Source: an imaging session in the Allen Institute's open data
# Inhibitory neurons in visual cortex hold a still picture, and twitches strengthen it

A motionless pattern might be expected to fade from the visual cortex within a second or two. In the inhibitory neurons of this mouse it did not. The cells gave a short burst when new stripes appeared, then their calcium signals built over about five seconds into a pattern that lasted as long as the stripes did. More than half of them distinguished two horizontal gratings that differed only in which bars were black and which were white. The body set the strength of that pattern. Twitches that typically moved the running wheel by less than a centimetre raised it by half, and running doubled it.

All of this happened in a novice that almost never gave the response it was being trained to give, although its legs showed that it noticed the stripes change.

## The circuit and the experiment

Inhibitory neurons control when and how strongly the excitatory cells of the cortex fire. Broadly, parvalbumin (PV) cells inhibit cell bodies, somatostatin (SST) cells inhibit dendrites, VIP cells inhibit other inhibitory cells, and neurogliaform cells spread slow inhibition near the surface. These classes are known to differ in their responses to vision and arousal (Bugeon et al., 2022). Here the calcium indicator jGCaMP8s was targeted to all inhibitory neurons, so the classes are mixed and cannot be named.

The recording followed 675 cell bodies for an hour in the primary visual cortex of one five-month-old female mouse. They lay in a column 400 µm wide, in eight planes each imaged about 9.5 times a second. The 339 "upper" cells sat 39–158 µm down, roughly layer 1 and upper layer 2/3. The 336 "deep" cells sat at 222–350 µm, reaching towards layer 4. Cells stacked in neighbouring planes were barely more alike than distant ones, so double counting is unlikely.

The mouse was in the first rewarded-response stage of a change-detection task (Groblewski et al., 2020). A static grating filled the screen and switched between horizontal and vertical 349 times, typically every 8.5 s, with no blank in between. Each orientation came in two versions, here called A and B, with black and white exchanged; their appearance is inferred from the protocol. A lick within a second of a change earned water, and free drops came at the start and after runs of misses. The mouse ran for 16% of the hour and rested, without licking, for 60%.

Activity is given as percent change in fluorescence, or in units of each cell's standard deviation over the session (SD). A cell counts as responsive only if its effect also survived full subtraction of the glow from the surrounding tissue.

## Most cells report where the stripes lie

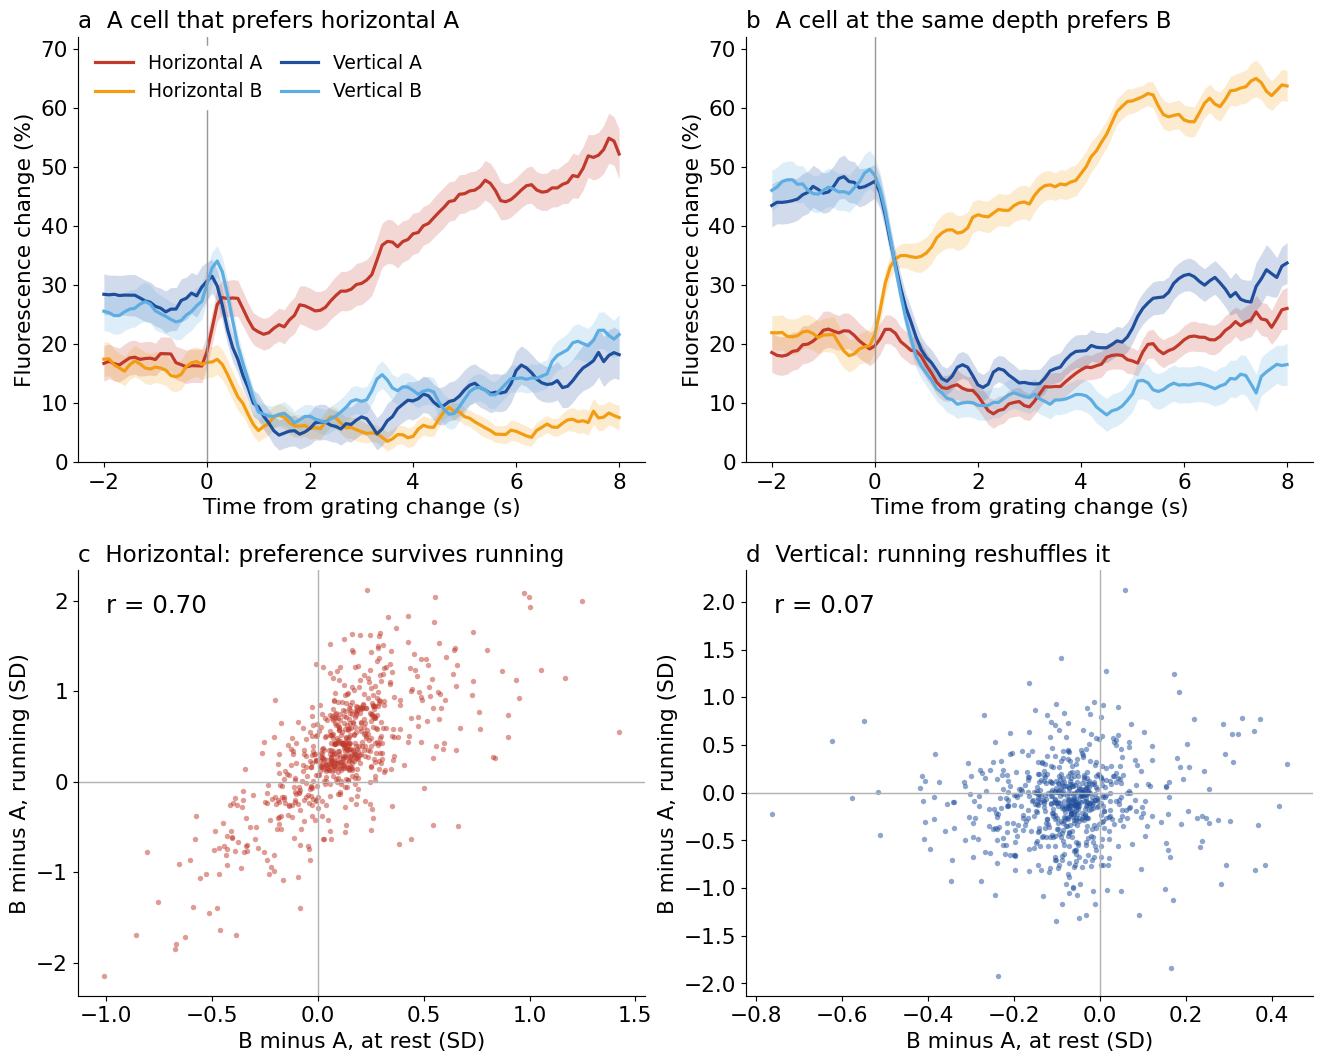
*Top: two of the most selective cells, both 304 µm deep. Bottom: each cell's preference between versions of a grating, at rest and during running.*

Three to six seconds after a change, 372 cells (55%) distinguished horizontal A from horizontal B. Of these, 264 preferred B and 108 preferred A. The two kinds were intermingled, with only a weak gradient across the column. By comparison, 333 cells (49%) distinguished horizontal from vertical, and only about 85 (13%) distinguished the two vertical gratings.

Exchanging black for white in the horizontal grating changed the pattern across cells about as much as rotating the stripes did: 0.32 SD per cell, against 0.27–0.35 for the four horizontal–vertical pairs. The population identified the horizontal version correctly in all 155 held-out presentations, where chance is half. The pattern from the first third of the session still worked without error in the last third. Movement did not differ detectably between the two gratings.

A little screen light did reach the microscope, more with B than with A, and it exaggerated the preference for B among the dim cells nearest the surface. But the leak was about a tenth of a typical selective cell's signal. It arrived at once, whereas the cells' signal grew for seconds, and it could not make neighbouring cells prefer opposite gratings.

Inhibitory cells are usually described as broadly tuned, because they pool input from many excitatory neighbours. Pooling across orientations need not erase position, however. A column this size views one small region of the screen. If a bright bar covers much of that region in one grating and a dark bar in the other, cells weighted towards light-driven or dark-driven input will split into two camps. That is the probable mechanism. A response to overall brightness could also contribute, since the two gratings may not have been equally bright from the mouse's viewpoint.

## Running reshuffles the code for vertical stripes only

Cells kept their horizontal preferences when the mouse ran. Preferences at rest and during running correlated at 0.70, and the resting pattern identified all 30 horizontal presentations seen while running.

Their vertical preferences largely failed to carry over. The correlation was 0.07, and the resting pattern identified 15 of 32 presentations during running, which is chance. Yet the information was present in both states. The cells distinguished the vertical gratings on 89% of resting presentations, and on 31 of 32 running presentations when compared with other running ones. The vertical pattern also drifted over the hour, but rest and running differed even when minutes apart. The overall balance shifted too. At rest, horizontal stripes held the population higher than vertical stripes (7.9% against 3.9%), while during running the two were equal (29% and 30%).

The simplest explanation of the reshuffling lies in the eye. Head-fixed mice are known to move their eyes mainly sideways (Meyer et al., 2020). A sideways shift slides horizontal bars along themselves and changes little on the retina, but it puts different vertical bars over each cell's receptive field. If this mouse held its eyes differently when running, cells tied to retinal position would behave as these did. Wandering gaze would also explain why the vertical signal was the weaker one. Eye position was not available, so this remains a guess.

## A change sets off a brief burst, mainly in deep cells

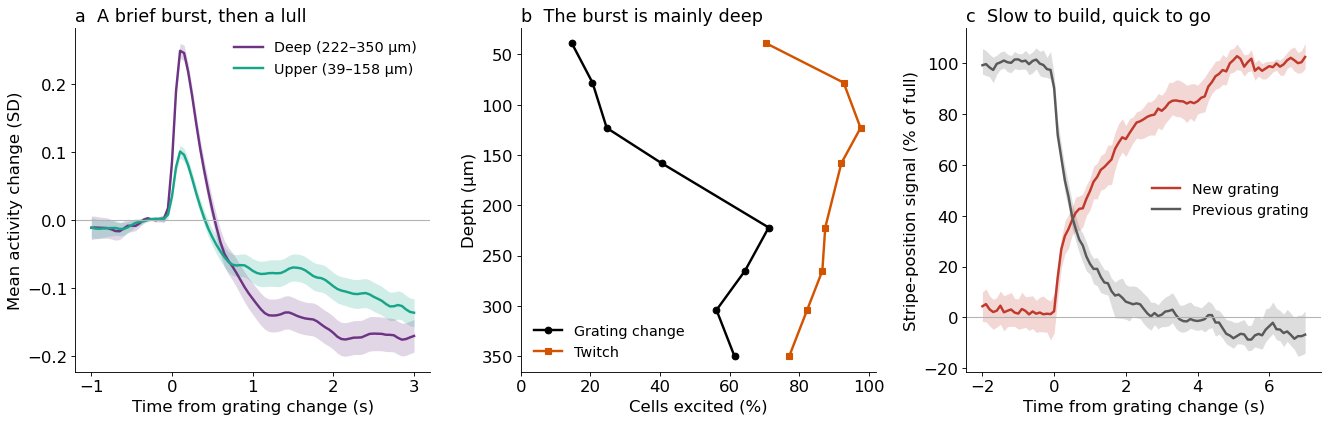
*Left and middle: responses to unrewarded changes, with the twitches described below for comparison. Right: the pattern separating the two horizontal gratings, as one appears or is replaced.*

A change of grating quickly excited 299 cells (44%) and suppressed 19. The burst peaked after 0.1–0.15 s and was over by half a second. It recruited 63% of deep cells but only 26% of upper cells, rising from 15% in the top plane to 71% at 222 µm. Weaker signals near the surface do not explain this, because among cells with the cleanest traces the shares were 69% and 28%.

The burst hardly depended on history. Its size was unrelated to how long the previous grating had stood, to water on the previous trial, or to time in the session. Changes came about seven seconds or more apart, so faster forms of adaptation would have been missed.

A lull followed. In the resting mouse, mean activity fell from 9.3% before the change to 5.4% two to four seconds after it, and took eight to ten seconds to recover, although the mouse moved just as often during the lull. The fall came entirely from changes to vertical stripes. After changes to horizontal, the mean stayed level at first and then climbed. The lull therefore probably reflects the loss of the stronger horizontal drive, and need not be an active suppression.

The speed and depth of the burst fit feedforward inhibition, in which input from the thalamus and layer 4 recruits PV cells. The upper planes should hold more VIP and neurogliaform cells, whose visual responses are known to be mixed (Bugeon et al., 2022). Depth is only a hint of identity here.

## The new pattern builds slowly and the old one goes quickly

The cells identified a new horizontal grating within 0.1–0.3 s, with 95% accuracy, and a few dozen mostly deep cells neared their full selectivity in little over half a second. But the population's sustained pattern took 1.1 s to reach half strength and 4.3 s to reach 90%. About four in five selective cells were more selective at five to six seconds than in the first second. During the 26 horizontal gratings that lasted over 12 s, the signal showed no fading by that time.

When the grating was replaced, the same pattern halved in 0.4 s and was 90% gone in about 2 s. This asymmetry could mean that the drive to these cells grows. But steady firing would give similar timings if calcium accumulated slowly and fluorescence rose with its square, and firing estimated from the traces was already at about 80% of its late selectivity within a second. The persistence is clear; how much of the growth is in spikes is not.

The previous grating left a faint trace. Five to six seconds into a vertical grating, the population still revealed which horizontal version had preceded it on 84% of trials, against at most 63% for mismatched trials. This trace was about a fifth of the original signal's size and bore little resemblance to it. Adaptation or lingering calcium in a few cells could account for it.

Calcium responses that grow over about ten seconds of a drifting grating are known in PV cells, VIP cells and some SST cells (Heintz et al., 2022). Here the growth came with a motionless image and was specific to the position of its stripes. One guess is that lasting, stimulus-specific inhibition quiets the excitatory response to whatever has stayed the same, so that the next change stands out. Excitatory cells were not recorded.

## At rest, the whole column pulses with twitches

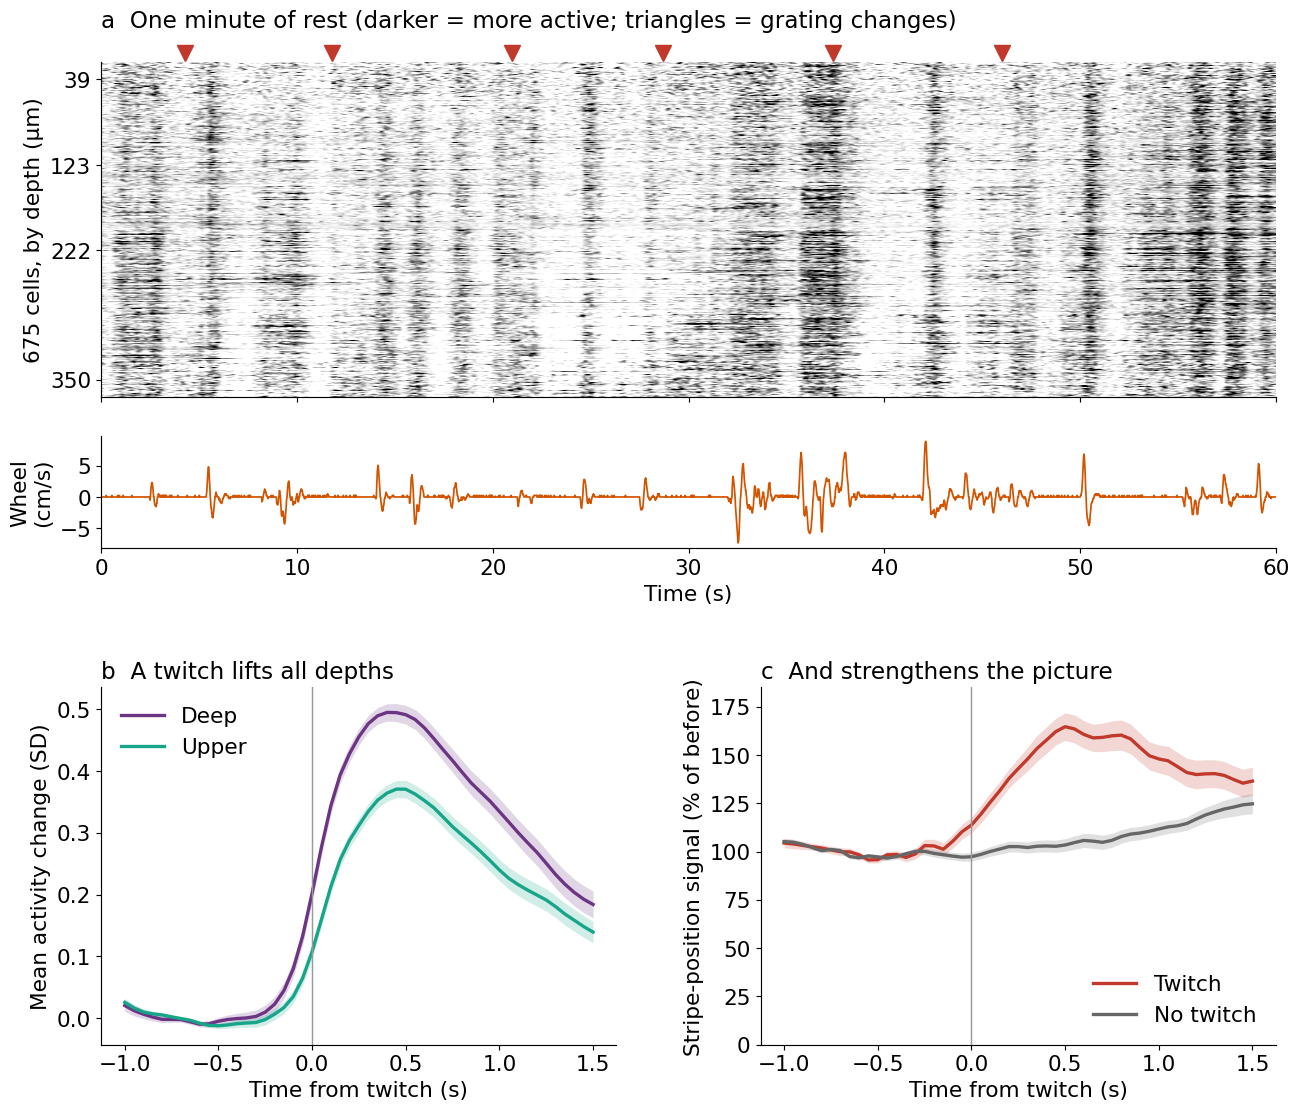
*In a minute rich in twitches, dark bands across all depths line up with wheel movements more than with grating changes. Below: averages around twitches.*

The most conspicuous events in the resting circuit were not locked to the screen. The population rose and fell together about 15 times a minute, in pulses about 1.3 s wide and typically 3.7 s apart. Wheel movement preceded or accompanied 85% of the peaks, compared with 30% of the troughs and 60% of random moments.

Across 331 twitches well separated from grating changes, the wheel moved a median of 7 mm. These twitches excited 584 cells (87%), including 89% of upper and 84% of deep cells. The mean rise, 0.37 SD, was about three times the burst that a grating change produced at rest. Equally quiet moments that did not end in a twitch produced no mean rise.

Activity began to climb about 0.15 s before the wheel registered movement and peaked about 0.45 s after. Cells brightened in a repeatable order, with a rank correlation of 0.73 between alternate twitches. The middle 80% reached half height within 0.19 s of one another. Cells at 222–265 µm led those at 78 µm by about 75 ms, although the top plane was not late. Late cells had slower signals generally, so the order may partly reflect calcium handling.

The pulse also carried the picture. The difference between the two horizontal gratings grew by 56% during a twitch, against 4% at matched quiet moments, and by about 40% once the slow build-up was complete. Movement of the brain under the microscope is a poor explanation, since it should dim many cells as it brightens others, and very few dimmed.

Axons that release acetylcholine and noradrenaline are known to follow brief changes in arousal and whisker movement across the cortex (Reimer et al., 2016; Collins et al., 2023). A twitch is probably the outward sign of such an event, which raises the gain of the circuit. Small eye movements that refresh the retinal image could contribute. So could an indicator that reports extra spikes more strongly in cells that are already active.

## Running holds the cells high and damps the pulses

Running raised activity in 549 cells (81%) and lowered it in fewer than 20. Mean activity went from 7% to 32%. The burst at a change grew 2.4-fold, and the sustained horizontal signal grew from 0.30 to 0.64 SD. The burst also became more dependable, lifting the population on 97% of changes during running against 74% at rest.

Meanwhile the cells became more independent. The mean correlation between their second-to-second fluctuations fell from 0.24 to 0.06, or from 0.15 to 0.04 with the surrounding glow fully removed. The resting correlation was nearly as strong for cells more than 300 µm apart (0.23) as for near neighbours (0.25). About a quarter of the resting fluctuation was thus shared across the whole column, with little local structure.

Running is known to recruit VIP, SST and PV cells together when a stimulus is present (Pakan et al., 2016), and so it is no surprise that few cells were suppressed. A likely reading is that arousal arrives in pulses at rest and stays on during running, which removes the largest source of shared fluctuation.

## The mouse noticed changes that it did not report

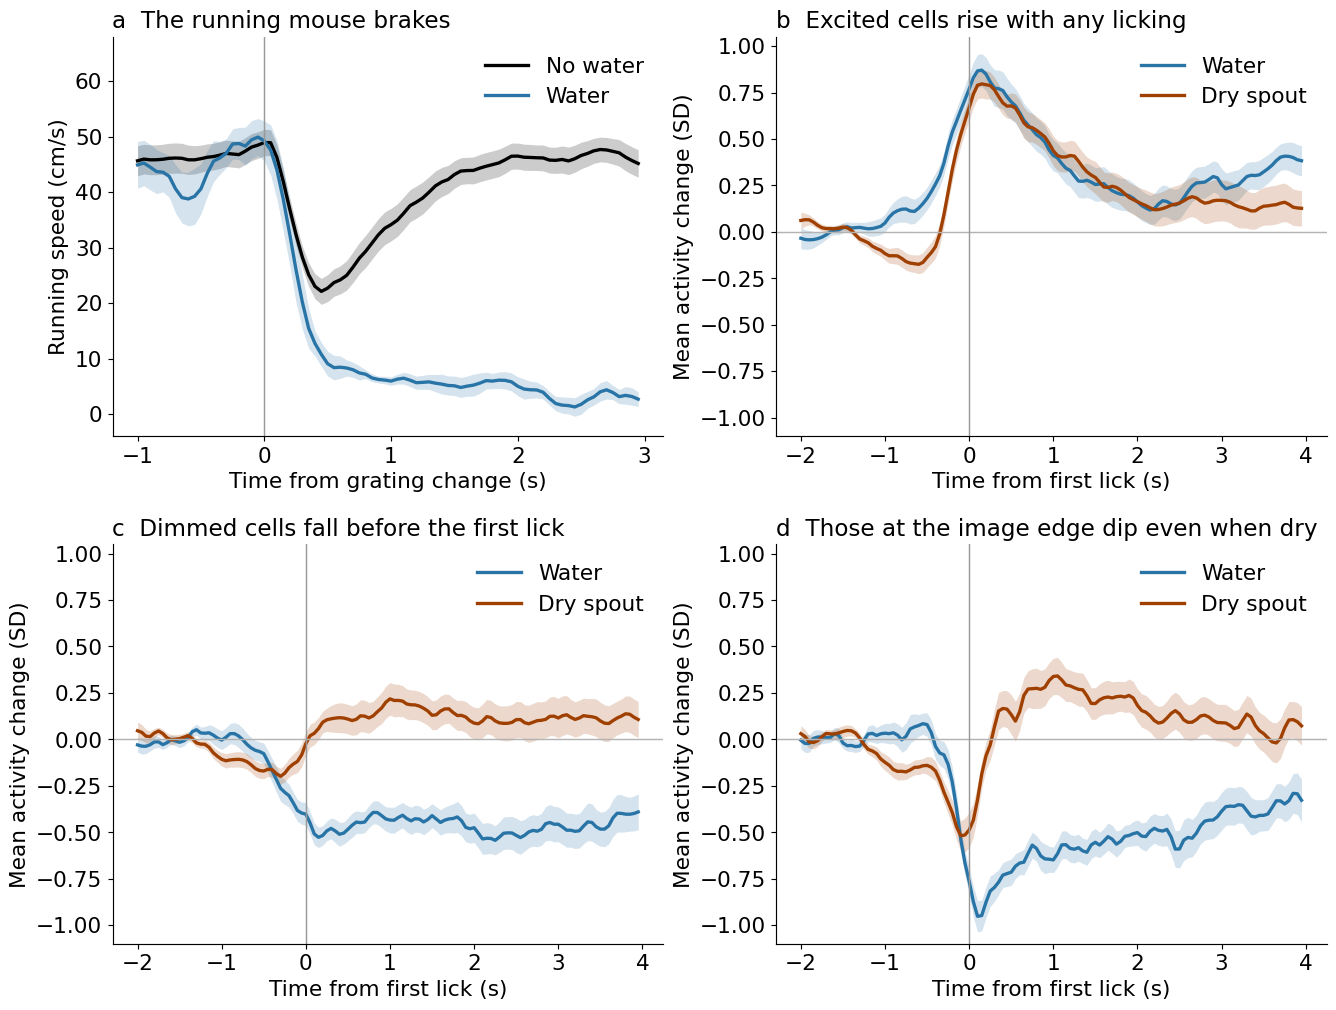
*a: speed around changes that came during running. b–d: cells that responded to free water, during drinking and dry licking. Dimmed cells are split into those inside the image (c) and at its edge (d).*

The mouse earned water on only four of the 315 changes that did not bring a free drop. By its licks it had learned almost nothing. But at the 59 unrewarded changes that caught it running, its speed fell from 47 to 24 cm/s. Slowing began after about 0.12 s, was deepest near half a second and was over by 1.7 s. The mouse slowed by more than a fifth at 81% of these changes, compared with 26% of random moments in a run. It licked at none of them.

The misses were therefore not failures to see, at least during running. Nor had the mouse lost interest in water. It collected every free drop, and its delay from change to first lick shortened from 0.92 s for the first ten drops to 0.51 s for the last ten.

The size of the inhibitory burst did not reliably predict how hard the mouse braked. Braking might be an innate orienting response routed through the midbrain, or an early learned pause to check for water. Either way, the missing link seems to lie between detecting the change and licking.

## Licking excites one group, and a smaller one dims when water arrives

Compared with unrewarded changes, 25 free drops delivered at rest excited 166 cells (25%) and dimmed 51 (8%). The excited group included 37% of deep cells and 12% of upper cells.

These looked like reward cells, but 36 bouts of licking at a dry spout raised them just as much: 0.59 SD, against 0.60 with water. Both kinds of bout began with a jerk of the wheel, so the cells probably follow the start of the action, or the arousal that goes with it. Reward is known to recruit VIP cells across the cortex (Szadai et al., 2022), but this session offers no evidence that the excited group signals water itself.

The dimmed cells fell by 0.53 SD with water and stayed low for several seconds, whereas they rose slightly after dry licks, by 0.11 SD. This is weak evidence for a water signal. Dry bouts were much shorter, typically 2 licks against 11, and most of the fall came before the first lick. About a third of these cells lay at the very edge of the image, against a tenth of all cells, and those dipped sharply at dry licks too, which points to brain movement. The rest could be targets of other inhibitory cells engaged as the mouse goes for the drop, but a posture that shifts the focal plane could also dim them.

## What the circuit appears to do

In this one mouse, inhibitory cells in the upper visual cortex carried three signals on different timescales. A burst, mostly in deep cells, marked most changes within about a tenth of a second. A cell-specific pattern persisted for many seconds and described the stripes, probably as they lay on the retina. A column-wide signal tied to movement scaled that pattern up and down. All three were present before the animal could perform the task. One session cannot show whether training alters them, but it does show that these cells already carried far more information about the screen than the mouse's licks revealed.

